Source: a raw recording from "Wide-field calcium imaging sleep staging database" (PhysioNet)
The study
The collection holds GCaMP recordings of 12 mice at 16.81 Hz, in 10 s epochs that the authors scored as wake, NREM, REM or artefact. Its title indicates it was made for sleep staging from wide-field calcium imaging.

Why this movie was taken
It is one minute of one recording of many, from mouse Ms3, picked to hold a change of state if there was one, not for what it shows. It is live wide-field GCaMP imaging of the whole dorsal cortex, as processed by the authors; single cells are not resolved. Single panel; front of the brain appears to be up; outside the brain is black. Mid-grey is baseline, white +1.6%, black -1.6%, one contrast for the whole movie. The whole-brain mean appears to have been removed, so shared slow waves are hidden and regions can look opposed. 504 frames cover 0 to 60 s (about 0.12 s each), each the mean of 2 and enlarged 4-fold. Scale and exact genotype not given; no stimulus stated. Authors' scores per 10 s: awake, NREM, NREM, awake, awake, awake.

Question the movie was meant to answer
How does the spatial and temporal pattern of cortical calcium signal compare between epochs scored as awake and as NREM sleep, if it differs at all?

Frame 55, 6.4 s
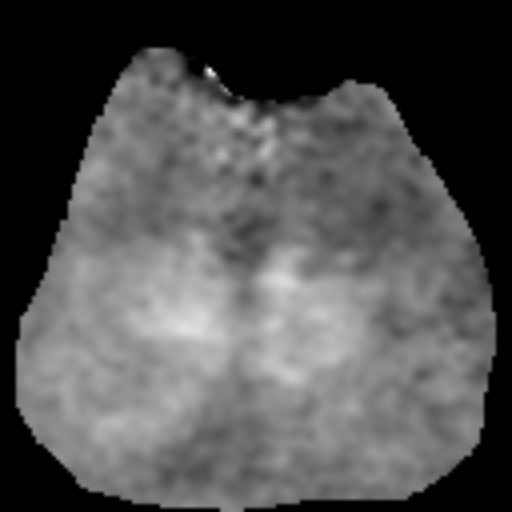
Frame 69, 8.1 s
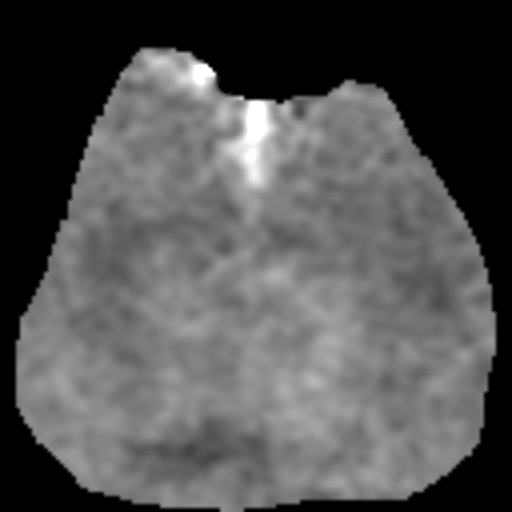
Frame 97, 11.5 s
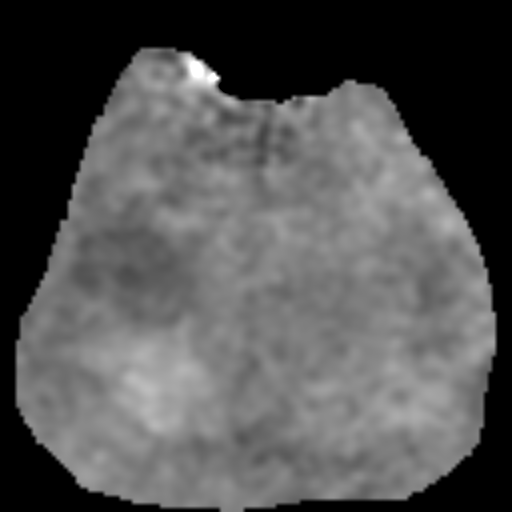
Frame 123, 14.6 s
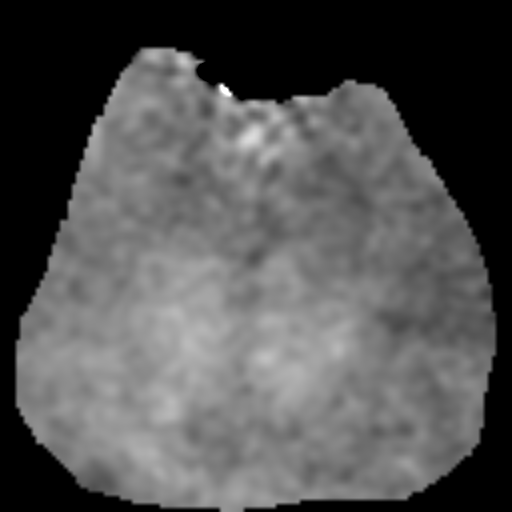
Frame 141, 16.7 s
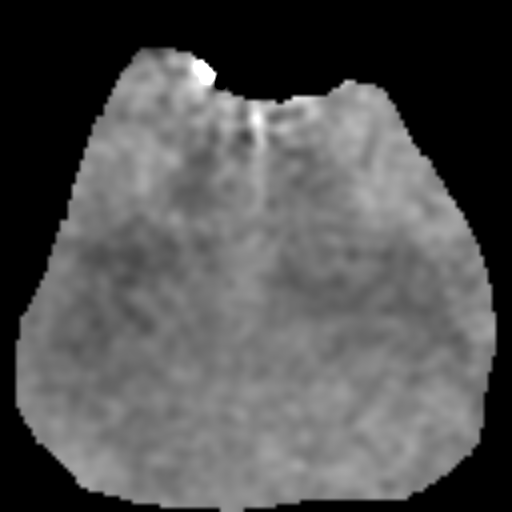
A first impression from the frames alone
A posterior doublet comes before each large medial parietal activation, in wake and in NREM. The notes report pulses at 5.3 and 6.1 s before the 6.4 s bout, at 13.1 and 13.9 s before the 14.4 s rise, and at 19.0 and 19.7 s before the sustained activation from 20.2 s. The pulse at 25.9 s is followed about 0.7 s later by the broad rise itself. Read together, this looks like one motif: posterior cortex fires once or twice, then a wider parietal-sensorimotor network is recruited within about half a second. Its starts are about 8, 6 and 6 s apart and continue across the wake-to-NREM score at 10 s. I infer either a slow excitability cycle that opens windows in which paired up states can spread, or a posterior trigger area whose second burst crosses a recruitment threshold. Infraslow swings of cortical excitability and arousal are known from other work. Exceptions count against it: the isolated pulse at 11.4 s and the more anterior 9.2 s bout. Only about 252 frames are distinct, so 0.7 s is about three distinct samples and the constancy of the interval is partly imposed by sampling.

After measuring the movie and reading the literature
Posterior pulses share a drowsy half-minute with bouts
In one minute from one sleepy mouse, 11 brief flashes of calcium signal at the back of the cortex fell in the same half-minute as 5 wider activations nearer the midline, but a strict pair of flashes before each activation was not found, and three other mice did not show the link.

What decides cause here, EEG/EMG, raw fluorescence with the mean restored and haemoglobin channels, is not available, so no mechanism is shown.

What is seen: in one minute from one mouse, posterior cortex gave 11 brief bilateral pulses, all between about 5 and 29 s and 10 of 11 in NREM-scored epochs. Event maps resemble each other (median r 0.38, against 0.04 at quiet times), except the 28.1 s event. Five wider posteromedial activations start in the same half-minute.

Four of five bouts have a pulse at or within one second before onset. Because both kinds of event share a drowsy window, the fair comparison is inside it: 4/5 against 2.2 (p=0.16), paired 3/5 against 0.84 (p=0.033, up to 0.21), pulses followed by a bout 6/11 against 2.4 (p=0.005). Loose coupling is therefore possible. A strict doublet is not: 5.1 s is a plateau, the 8.8 s bout has no pulse, the 11.3 s pulse has no bout, and the last pulse clearly leads in only 1 of 4 linked bouts. A 6-8 s cycle is not supported.

The link at the main threshold repeats in 0 of 5 other movies. Ms3_fc1, the same mouse, has similar pulses and no sizeable bout; a lowered threshold gives 3 of 9 paired small rises (p=0.01), which counts partly for coupling. Ms2, Ms7 and Ms4 have 0 of 6, 1 of 18 and 0 of 10 bouts preceded by a pulse; regions there were placed by eye.

I favour shared state: focal posterior transients of light sleep coinciding with arousal-like activations. Calling them slow waves is inference and did not pass its one test: 3 of 9 gaps fall at 0.5-1.0 s, no more than random (p=0.19), widths are short, and in Ms3_fc1 only 4 of 10 pulses are in NREM. Simple spill of the pulses into the medial region was also not supported.

Processing matters. The frame mean is forced to zero, so frontal darkening and absolute order cannot be trusted. Re-referencing keeps 9-11 of 11 pulse times and four of five bouts, but a frontal reference loses the 8.8 s bout and creates others. Three of five bouts share a vessel-like pattern, and a midline streak follows by 1.07 s, so blood or movement probably contributes late. Averaging to 8.4 Hz limits lags to 0.12 s, and the minute was picked for a state change.

The nearest paper opened, PMC5401891, describes visual-to-motor slow-wave motifs that become more common as anaesthesia lightens. What remains new is a weak association in one mouse. The source record has no paper text.

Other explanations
(1) Real but loose coupling, posterior activity raising the chance of a bout, including a posterior-to-anterior travelling wave: about 25%. FOR: 6/11 pulses followed by a bout, p=0.005; posterior-to-medial shift at 6.1, 13.9 and 19.6 s; low-threshold pairing in Ms3_fc1. AGAINST: one mouse, post hoc thresholds, 0 of 3 other mice, order unclear in 3 of 4.
(2) Strict trigger whose second burst crosses a threshold: about 5%. AGAINST: 3 of 5 bouts paired, 1 of 4 with a clear final-pulse lead, pairs without sizeable bouts in Ms3_fc1.
(3) A 6-8 s excitability cycle: about 5%. AGAINST: five events, gaps 2.9-6.9 s, no 0.15 Hz peak; the infraslow cycle in print is ~50 s.
(4) Mean removal, motion or residual blood signal producing most of the pattern: about 20%. FOR: frame mean forced to zero (s.d. 0.003%), vessel pattern and delayed midline streak, very brief pulses. Frontal re-referencing changes the bouts (13 instead of 5; 8.8 s lost). AGAINST: 10 of 11 pulse times survive frontal referencing, 9 of 11 lateral, 11 of 11 median; the bouts at about 6, 14.3, 19.5 and 26.4 s survive all four references.

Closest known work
Nearest: PMC5401891 (passages opened). Voltage imaging in mice from anaesthesia toward waking; recurring slow-wave motifs, one from visual cortex to secondary then primary motor cortex ('V to M', posteroanterior), more prevalent as anaesthesia lightens. Same: posterior origin and forward spread near awakening. Differs: anaesthesia/sedation, voltage, global waves, no pulse-pair-then-bout claim. Left as new: only an unproven loose pulse-to-bout association in one mouse.
PMC7096182 (passages opened): around hippocampal ripples in sleep or under urethane, the medial (retrosplenial, posterior parietal) and visual subnetworks are the most activated, medial to lateral. Same regions; differs in having hippocampal recording and a different order.
PMC8291975 (passages opened): microarousals lock to a ~50 s cycle in mouse NREM; different time scale and method.
PMC7758068 (passages opened): arteriole and blood-volume changes between sleep and wake in head-fixed mice; supports the vascular caution, no pulse motif.
PMC7189682 (passages opened): delta-band GCaMP waves under ketamine, 0.5-3 Hz.
PMC9722264, PMC11116703, PMC8802326: search results only, not opened.

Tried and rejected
Whole-minute shift null (p about 0): rejected as main test because of shared clustering. Interval-shuffle null in 4-30 s: pre 4 vs 2.3, p=0.12; paired 3 vs 0.83, p=0.017; followed 6 vs 2.5, p=0.012. Threshold sweeps. Absolute pulse threshold across movies: no coupling in other mice. 0.15 Hz: none. Slow-wave spacing: 3 of 9 gaps, p=0.19, not above random. A phase-randomised autocorrelation null was started in a check but not computed; only the gap test there counts. Spill of pulses into the medial region: not supported. Re-referencing to frontal, lateral and median signal: pulses mostly stable, weaker bouts reference-dependent. Duplicate frames: excluded. The zero-lag r=0.69 in Ms4 probably reflects adjacent regions and was not used. A search for focal posterior activation before arousal found no direct match.

